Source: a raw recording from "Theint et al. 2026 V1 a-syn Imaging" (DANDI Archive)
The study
Lewy body dementias involve alpha-synuclein aggregates in cortical neurons and impaired visual perception. The authors inject primary visual cortex (V1) of Thy1-jRGECO1a mice with alpha-synuclein pre-formed fibrils, which seed aggregates, or a control solution, and image awake mice through a cranial window over the following months.

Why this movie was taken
It is one of many recordings of spontaneous or grating-evoked activity, made to compare neuronal activity across mice and months. Here head-fixed mouse 600 faces a black screen 2 months after injection; which injection it got is not stated. Two-photon imaging, upper layers of V1. jRGECO1a (red, shown in grey) brightens when neurons and their processes fire; it does not report aggregates. Left: fluorescence. Right: dF/F above each pixel's 30th percentile, 0% black to +90% white, smoothed; faint flickering grain is photon noise. Each frame averages 4 raw frames taken at 10 Hz, so 0.4 s per frame; 59.6 s excerpted from a longer recording (raw frames 1275-1874 of 3000). Pixels 1.1 µm. Sideways motion was aligned; motion in depth and bleaching were not corrected. No stimulus is given.

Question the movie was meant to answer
Which neurons and processes are active without visual stimulation, how often, and is their activity related?

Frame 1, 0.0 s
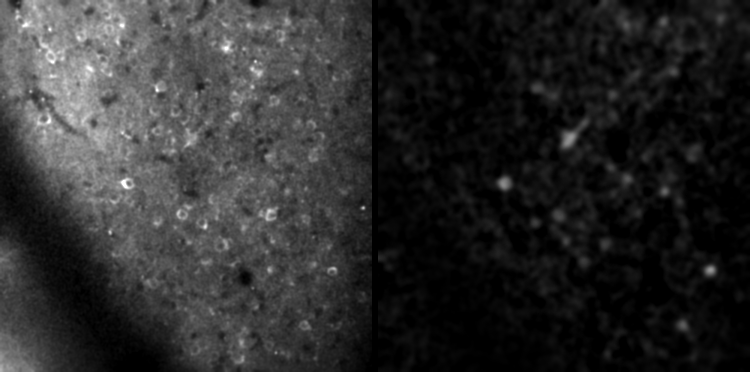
Excitatory neurons in the upper layers of V1, mostly pyramidal cells given the Thy1 promoter, are being watched as they fire in an awake mouse. Many somata appear as rings because jRGECO1a fills the cytoplasm and is largely kept out of the nucleus. The grainy glow between them is neuropil, the mesh of dendrites and axons. The broad dark band is probably the shadow of a large surface vessel, and many smaller dark spots are probably capillaries or unlabelled cells.

Spikes open voltage-gated calcium channels, and the indicator brightens quickly, then fades. In Thy1-jRGECO1a mice somatic signal halves in about 110-180 ms (PMC6181368), so a short burst can vanish from one 0.4 s frame to the next, and a cell that stays bright is probably still firing. In front of a black screen, this firing must come largely from recurrent cortical circuits, ongoing thalamic input and arousal or movement. Alpha-synuclein is concentrated at presynaptic terminals, so seeded aggregates could alter this traffic, but the indicator cannot show them and the injection is unstated.

At this moment activity is sparse. A few somata stand above their own baselines, including two bright ring-shaped cells, while most labelled neurons are near rest. The strongest signal fills a cell body and a tapering process, probably its apical dendrite running obliquely through the plane. The neuropil is nearly quiet, giving no sign of a population-wide event.

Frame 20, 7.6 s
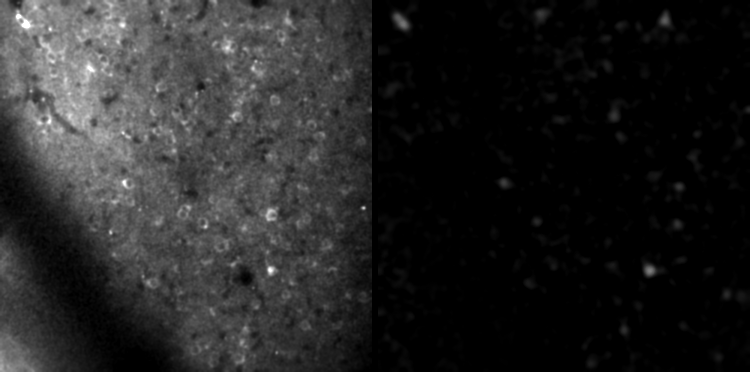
Firing passes among small, changing groups of neurons, interrupted once by a brief rise shared across the neuropil. The neuron with the tapering process is back near baseline by 1.2 s, when a small cluster of neighbouring somata is active beside a very bright cell that has been firing since 0.4 s. One member of that cluster is still raised at 2.4 s, and another neuron stays raised from 4.0 to 5.2 s, suggesting longer or repeated spiking.

Some cells are active again and again. The bright ring-shaped neuron nearest the vessel shadow is active at 0.0 s, from 2.4 to 3.6 s and at 5.2 s, dimming between, while a compact cell beside a dark round spot is active by 4.0 s and still is at 7.6 s. Such uneven participation probably reflects differences in excitability and recurrent input.

The neuropil rises broadly at 1.2 s, lifting the field about 6% above its median, and is quiet by 2.4 s. This is probably a short shared input; arousal could drive it, and because the vessel shadow brightens as much, a brightness or depth change may contribute. The circuit is then quiet, with at most a slight neuropil rise around 5 s, and by 7.6 s few cells are active.

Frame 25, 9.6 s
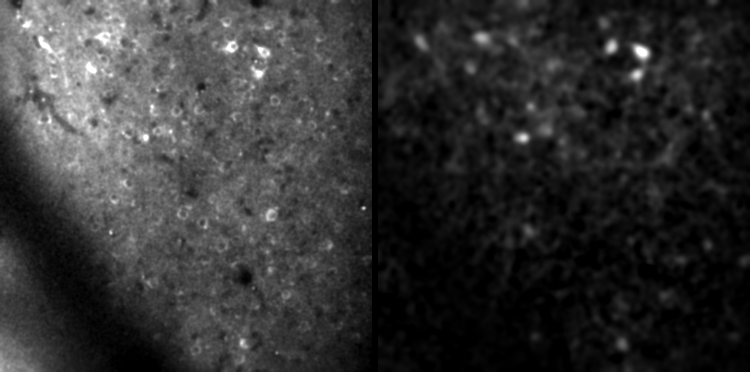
The local circuit moves from near silence into a more active state, with shared drive building in the neuropil and a few neurons firing strongly on top of it. The compact cell by the dark round spot fades by 8.4 s, just as the neuropil begins a weak, grainy rise. By 9.6 s that rise is clearer, mainly in the half of the field where most of the bright somata lie. It probably reflects axons and dendrites carrying common input, perhaps with arousal or movement, though a depth shift could add to it.

Three neighbouring somata join in sequence: one is strongly active at 9.2 s while the other two are only starting, then those two brighten at 9.6 s as the first declines. Their staggered timing is hard to explain by motion alone and suggests shared input or local recurrent excitation, but 0.4 s frames cannot show who drives whom. Another neuron farther off brightens sharply at 9.6 s, while two cells active at 8.8–9.2 s have faded, so recruitment remains selective.

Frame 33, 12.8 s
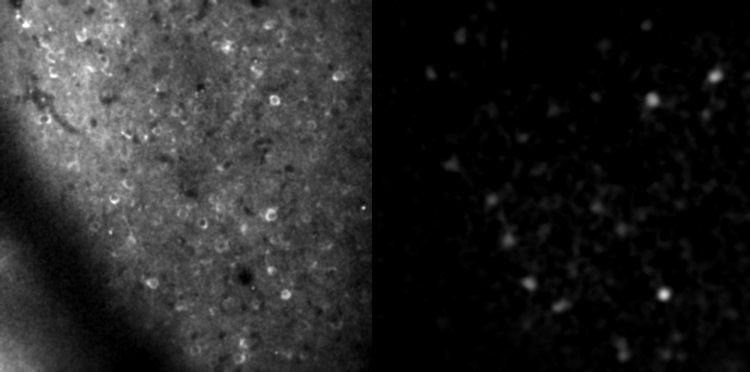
The active state spreads across the field and swells a second time before it collapses, while firing passes to other neurons. At 10.0 s the neuropil rise covers nearly the whole visible cortex as the three neighbours dim. It persists with dips and at 12.0 s is about as strong as at 10.0 s, with more somata active than in any earlier frame; it then falls within 0.8 s and is gone by 12.8 s, as though a shared drive lasting a few seconds had ended. A thin process at the field's edge, beyond the vessel shadow, lights up at 10.0 s and again, in the same place, at 12.0 s. It is probably a neurite active with the population, though a depth shift could also bring it into view, and the spread need not be a travelling wave.

Somata still follow individual schedules. One neuron peaks sharply at 11.2 s and a close neighbour joins at 11.6 s as it dims, while the lower member of the trio brightens again at 11.2 s. A ring-shaped cell in the other half of the field, near the largest dark round spot, stays raised from 10.8 s and is bright again at 12.8 s, when the neuropil is quiet. Probably, local or cell-specific input can sustain firing without strong population drive.

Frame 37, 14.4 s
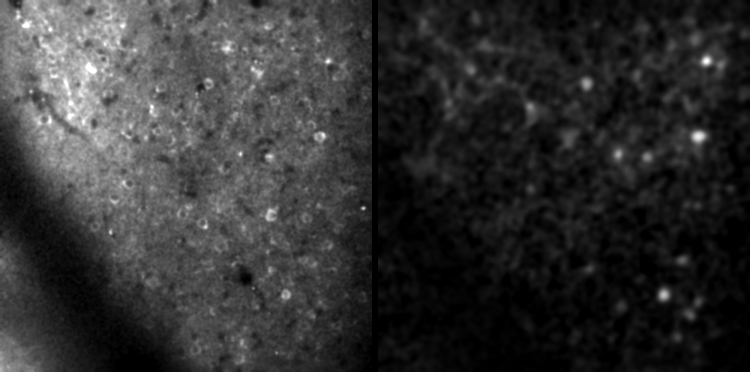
The local circuit falls nearly silent, then enters another active state about two seconds after the last one ended. By 13.2 s most of the somata active at 12.8 s have faded and the neuropil is dark, the whole field standing about 9% below its median. Resting structures stay as sharp as in any frame, so this is probably a real pause, though a brightness change cannot be excluded. The neuropil rises again at 14.0 s, first in the half holding most bright somata, and is clearer and broader by 14.4 s.

One neuron and a weaker cell begin brightening at 14.0 s and strengthen by 14.4 s, when that weaker cell's neighbour and two more distant somata join. The cell near the largest dark round spot fades by 14.0 s, then brightens again, so it takes part in both quiet and active periods.

Nothing at the onset shows the tissue moving: at 14.0 s the somata and capillaries still match their average pattern. The rise therefore looks mainly neural, through shared synaptic input, with arousal a possible but unseen source. Thread-like processes near the vessel shadow may be active dendrites or axons, although a small depth shift at 14.4 s could also have helped bring them into view.

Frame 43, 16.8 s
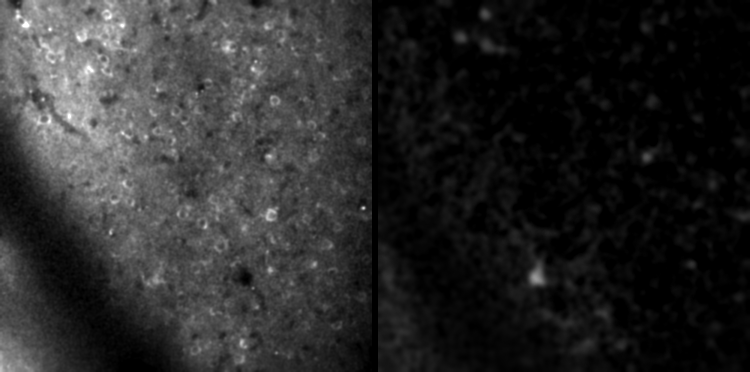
The active state reaches its height, then collapses into near silence within about a second, so the shared drive is brief. The neuropil stays raised across much of the field at 14.8 and 15.2 s, weakens at 15.6 s and is mostly dark by 16.0 s.

Neurons within it keep different schedules. One stays bright from 14.4 to 15.2 s, suggesting sustained or repeated spiking, while a compact neighbour peaks at 14.8 s and falls within 0.4 s. Near the largest dark round spot, the ring-shaped cell is still active at 14.8 s as a cell beside it brightens, and has faded by 15.2 s, probably separate inputs rather than one relaying to the other.

As the neuropil quiets, a triangular cell nearer the vessel shadow strengthens from 16.0 to 16.8 s. Its shape and a faint upper process suggest a pyramidal neuron responding to local input. Weak signal also rises within the shadow, but somata and capillaries elsewhere match their resting pattern as well as in any frame, so a depth shift is an unlikely explanation for this neuron's brightening.

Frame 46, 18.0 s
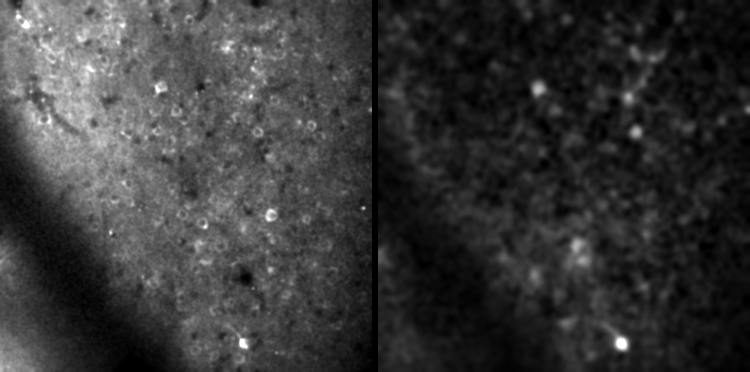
The local circuit moves into another active state, about four seconds after the last one began. Before the neuropil rises strongly, firing has already spread to scattered somata. The triangular neuron peaks at 17.2 s, together with a weak neuropil rise, as two side-by-side cells and several others brighten, then dims at 17.6 s while a different scattered set is active. The broad neuropil rise follows at 18.0 s, suggesting that shared drive joins firing already under way.

A neuron near the field's edge is active at 17.2 and 17.6 s, then becomes the brightest cell at 18.0 s, when a thin process attached to it also lights up. This probably reflects a burst, with back-propagating spikes admitting calcium into a dendrite. A forked process leading to another soma appears in the same frame, likely an active dendrite, though a depth shift could have exposed either. Two neighbouring bodies near the largest dark round spot brighten together, so common input is plausible.

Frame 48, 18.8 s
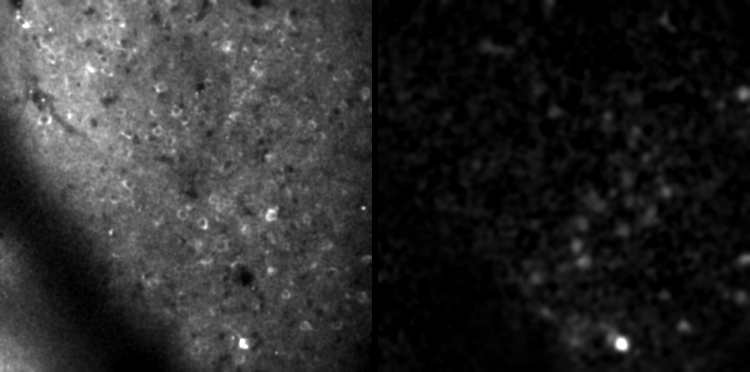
The active state collapses within about 0.8 s, much as the earlier ones did. The neuropil signal weakens at 18.4 s and is nearly back to its usual level by 18.8 s, leaving small groups of cells active. The neuron near the field's edge remains brightest through all three frames; since this indicator halves within about 0.2 s in these mice, the cell must have kept firing. Of the two bodies near the largest dark round spot, the upper one peaks at 18.4 s while its partner does not, so whatever input they share leaves each its own response; both are weaker by 18.8 s.

At 18.4 s a straight process ending at a soma lights up, probably a dendrite of that neuron, and fades by 18.8 s while the soma stays faintly raised. The forked process of 18.0 s has already gone. Resting structures match their usual pattern slightly less well at 18.0 and 18.4 s and recover by 18.8 s, so a small depth shift may have helped reveal these processes. The edge neuron's burst is safer, because it stays bright after that match returns.

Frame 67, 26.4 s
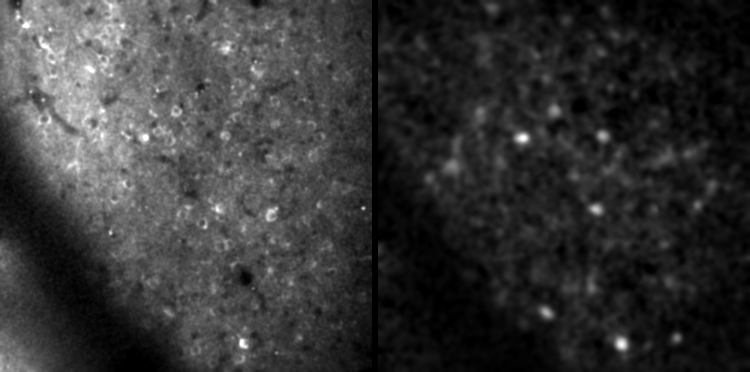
The local circuit rests for several seconds, is broken by one brief synchronous event, then enters a new active state. At 19.6 s the whole field drops about 10% below its median with structures in place, probably a pause, though the vessel shadow dims as much and a brightness change cannot be excluded. By 20.0 s the neuron near the field's edge has faded close to baseline. The neuropil stays quiet through 24.0 s while small, changing sets of cells fire weakly. The compact cell beside the largest dark round spot, the one active early in the movie, is raised through most of this rest and strongest at 20.4 s, again without population drive.

At 24.4 s the neuropil jumps across the whole field for a single frame, with several somata bright on the side away from most bright cells, and is gone by 24.8 s. Shared firing lasting only a few hundred milliseconds would produce this, though the shadow brightens too.

At 25.2 s a ring-shaped neuron brightens. By 26.4 s the neuropil rise is broad and that cell has dimmed, while a neighbour and several scattered somata are bright. The edge neuron is active again, so it joins successive active states. Gaps of about six and two seconds argue against a fixed rhythm. Resting structures match their usual pattern less well at 26.4 s, so a depth shift may exaggerate this rise.

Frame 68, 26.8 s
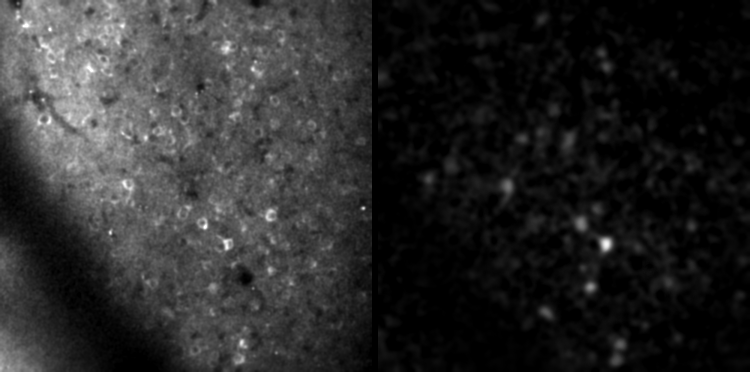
The active state ends abruptly, with the neuropil rise of 26.4 s almost gone one frame later and firing now confined to a different small group of neurons. The brightest cell at 26.4 s drops nearly to baseline, and the edge neuron and other scattered somata weaken or disappear. In Thy1-jRGECO1a mice the somatic signal halves in about 110-180 ms (PMC6181368), so one 0.4 s frame is long enough for calcium to clear once spiking stops. The collapse therefore fits a real and sudden end to shared firing. Resting structures also return closer to their usual pattern, so a small depth shift may have added to the rise and its fall.

The newly bright cells are hard to dismiss as motion. A ring-shaped neuron near the largest dark round spot becomes the strongest, while a close neighbour and another nearby soma brighten more weakly, perhaps through shared local input. Nearer the vessel shadow, the ring-shaped neuron that fired repeatedly early in the movie lights up together with a thin tapering process, probably a dendrite carrying calcium as the cell fires.

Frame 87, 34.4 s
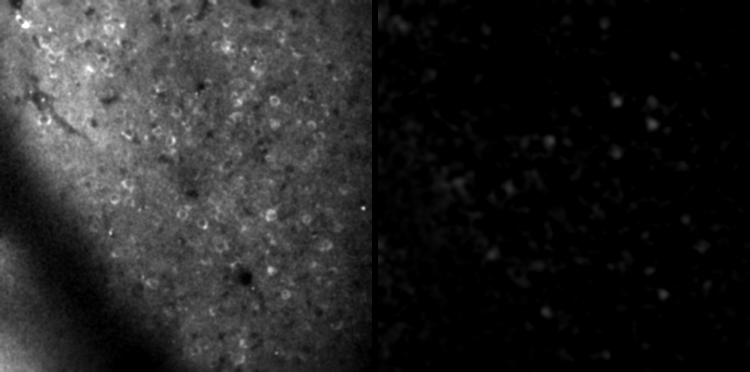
The local circuit settles into a quieter phase, with firing still passing among small groups and the neuropil making only small rises of 2-3%, near 28.4, 31.2, 32.4 and 33.6 s. A one-frame dip at 31.6 s separates two of them. None matches the earlier active states, so shared drive is probably low.

Two widely separated neurons are strongly active at 28.0 s and near baseline by 29.2 s, as expected for short bursts. At 30.4 s several scattered somata brighten over dark neuropil, among them a triangular cell with a process at the field's edge, probably a pyramidal neuron.

Some neighbours share timing, but loosely. Two adjoining bodies beyond the largest dark round spot are bright together at 32.0 s, consistent with common input. The upper one is the edge neuron of the earlier active states, which fired at 18.0 s with little sign of its partner. Another adjacent pair is weakly raised at 32.0 s, but only one member strengthens by 33.2 s.

By 34.4 s only a few somata are faintly raised. Their neighbours' rings remain sharp, so this near silence probably reflects reduced firing rather than loss of focus.

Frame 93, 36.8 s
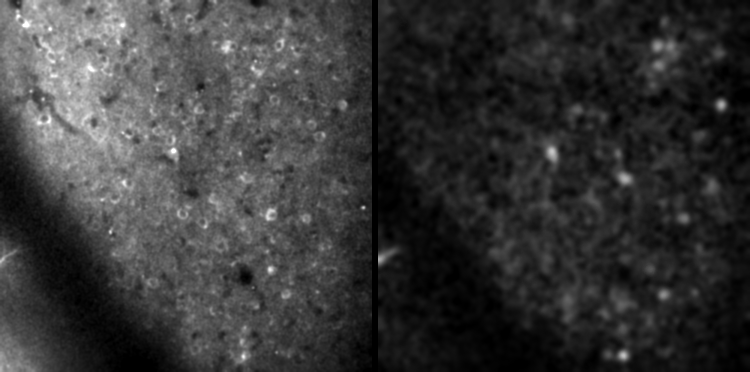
The local circuit leaves its quiet phase and enters another active state, after a weaker rise that failed to last. At 35.2 s the neuropil brightens patchily and a few scattered somata fire, but this fades by 35.6 s. At 36.0 s almost the whole field falls below threshold, about 11% under its median, except a triangular cell, probably a pyramidal neuron. Somata and capillaries stay in register and the indicator clears fast enough, so a real pause in shared firing is plausible; the vessel shadow dims equally, so a brightness change remains possible, but motion is not the likely cause. The neuropil then climbs weakly at 36.4 s and broadly by 36.8 s, consistent with returning shared drive.

Recruitment is again staggered. Two bodies beside the triangular cell start weakly at 36.4 s and strengthen by 36.8 s as it fades, so local excitation or common input is plausible. Another soma peaks at 36.4 s and is gone one frame later, as two separated neurons brighten sharply.

A bright process appears beyond the vessel shadow in the same place as at 10.0 and 12.0 s. It is probably the same neurite firing with the population again, although a repeated depth shift could also expose it.

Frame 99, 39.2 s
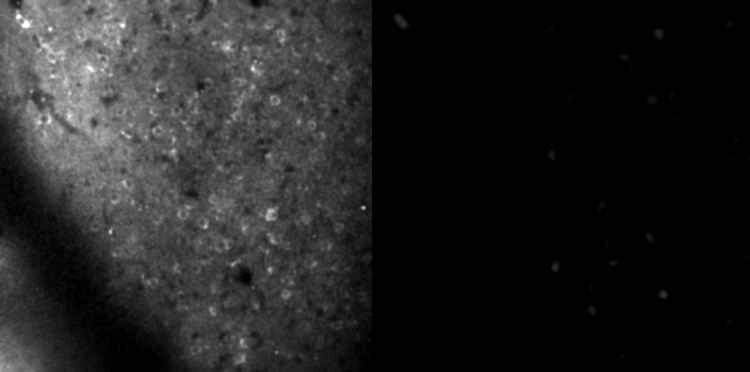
The active state breaks into two surges, the second strongest in one patch, each drawing in different neurons. At 37.2 s, with the neuropil still raised, a teardrop-shaped neuron fires strongly, and so does the lower of the two adjoining bodies near the field's edge, this time with little sign of the upper. The neuropil falls by 37.6 s, yet a neuron against the largest dark round spot brightens abruptly with a faint process, consistent with a burst spreading calcium into a dendrite. At 38.0 s the neuropil rises again, most clearly between that neuron and the vessel shadow, where several somata are active. This patch fits shared local input better than a field-wide brightness change, though motion could still contribute.

The teardrop neuron dips, then brightens again at 38.4 s, suggesting renewed spiking. Activity weakens by 38.8 s. At 39.2 s nearly the whole field drops about 10% below its median, while the somatic rings stay sharp and in place. The indicator can clear this fast once spiking stops, so a near-total pause after the surge is plausible and tissue motion is unlikely. The vessel shadow dims slightly more than the cortex, however, so a general brightness change may exaggerate the silence.

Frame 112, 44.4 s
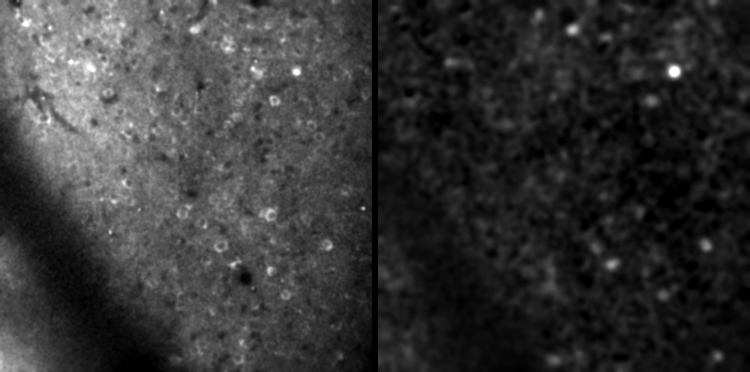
The local circuit recovers from its near silence, rests, then becomes active again in two phases. Weak background signal returns by 40.0 s, so the deep drop at 39.2 s was brief. One neuron fires strongly at 40.0 s, is dimmer at 40.8 s and near baseline by 41.6 s, so its firing probably tapers off over about a second.

The neuron against the largest dark round spot, active at 37.6 s, is bright again from 42.0 s, before the neuropil has risen much, so it probably receives recurring input. By 42.8 s the neuropil has risen mainly on the side away from the vessel shadow, and several scattered somata fire. This patchy rise fits local drive, and is mostly gone by 43.6 s. A ring-shaped cell stays raised from 42.8 to 44.4 s, outlasting it, and another, the ring-shaped cell near the dark spot, becomes the brightest in the field at 44.0 s.

The 44.4 s rise is broader, and a compact cell lights up abruptly. Capillaries and resting somata match their usual pattern less well at the same moment, a sign that the tissue has shifted in depth. Movement may bring arousal, and the shift may also inflate both changes.

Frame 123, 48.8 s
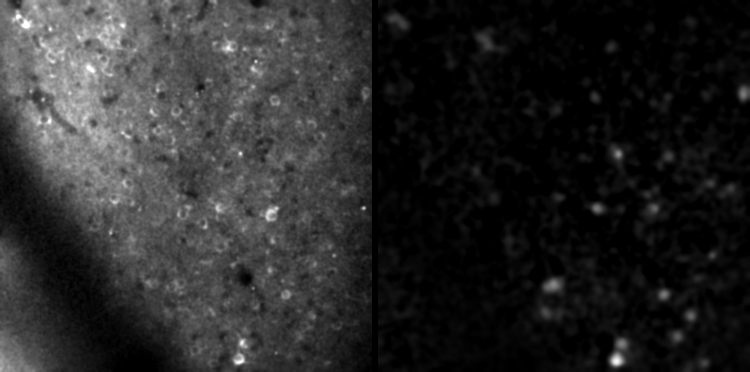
A local ensemble forms and fires together for about three seconds while the neuropil stays moderately raised. By 45.2 s the compact cell dims as its ring-shaped neighbour is very bright, with another nearby soma joining. All three are strong at 46.0 s; by 46.4 s the compact cell dominates while the ring-shaped one fades. Their overlapping but unequal timing suggests recurrent excitation or common input, and the compact cell's repeated flashes make its first one unlikely to be only motion.

Two of the three are still moderately raised at 47.2 s, the compact cell flares once more at 47.6 s, and all are near baseline by 48.0 s, together with the neuropil. Resting structures depart most from their usual pattern between 44.4 and 47.2 s and then return, so the tissue probably sat at a slightly different depth for these seconds, which may have exaggerated the ensemble; its separate rises and falls still require changing firing.

Firing meanwhile moves elsewhere. The neuron against the largest dark round spot is strong through 47.2 s, as the ring-shaped cell near it begins a rise that stays at its brightest from 47.6 to 48.4 s. By 48.8 s the two adjoining bodies beyond the spot, the earlier co-active pair, are bright together over very quiet neuropil, the lower having started first, so shared local input remains plausible.

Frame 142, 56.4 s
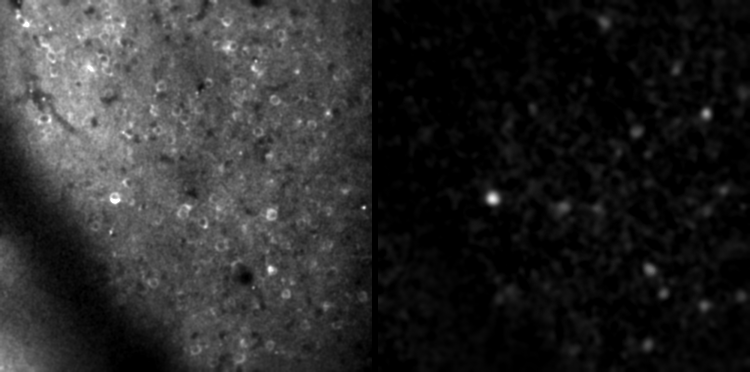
The local circuit pauses, makes a modest excursion into shared activity, then returns to sparse firing in which a few neighbours are prominent. The field dips at 49.2 s; at 49.6 s the neuropil rises broadly away from the vessel shadow while scattered somata fire, and it declines over the next two seconds. The two adjoining bodies are still active at 50.0 s, but the upper one is now stronger, so even co-active neighbours keep separate spike timing; both are near baseline by 51.2 s.

A compact cell beside the largest dark round spot and its ring-shaped neighbour, both active on and off since early in the movie, now fire within the same few seconds, but mostly in turn. The ring-shaped cell is raised alone at 48.8 s and is very bright at 50.8 s, with a faint process; the compact cell dominates at 52.0 and 52.8 s; both are strong at 54.0 s over dark neuropil, and a third cell nearby joins them at 54.4 s. The first two nearly fade at 55.2 s and are raised again at 56.4 s. They may share some local input, but turn-taking this uneven argues against tight coupling.

At 56.4 s a neuron near the vessel shadow brightens abruptly amid sharp neighbouring rings, suggesting a genuine burst.

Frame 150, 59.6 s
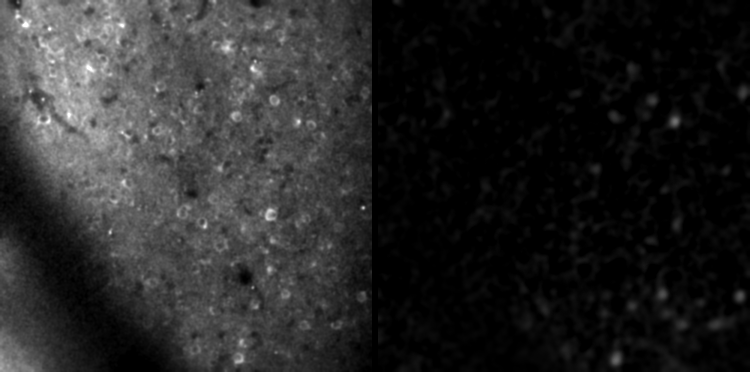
The local circuit makes two short, weak shared rises and ends the movie nearly silent. The neuropil rises thinly at 56.8 s, falls back at 57.2 s, rises again at 57.6 s and is dark by 59.2 s. The process beyond the vessel shadow lights up at 58.0 s in the same place as in earlier active states, so it is probably the same neurite active again, though a depth shift could contribute.

The neuron near the shadow that flashed at 56.4 s is almost at baseline one frame later. The indicator in these mice is fast enough for that, so this looks like a short burst that simply stopped.

Neighbours again fire close in time but unequally. Beside the largest dark round spot, the ring-shaped cell overtakes its compact partner at 56.8 s, and both fade by 57.6 s. Of the two adjoining bodies beyond it, the lower is raised at 56.8 and 59.6 s, the upper from 57.6 to 58.4 s. Elsewhere, a neuron brightens sharply at 58.0 s and two neighbours strengthen at 58.4 s as it dims. Such loosely related firing fits weakly shared input, on top of irregular, brief population drive.

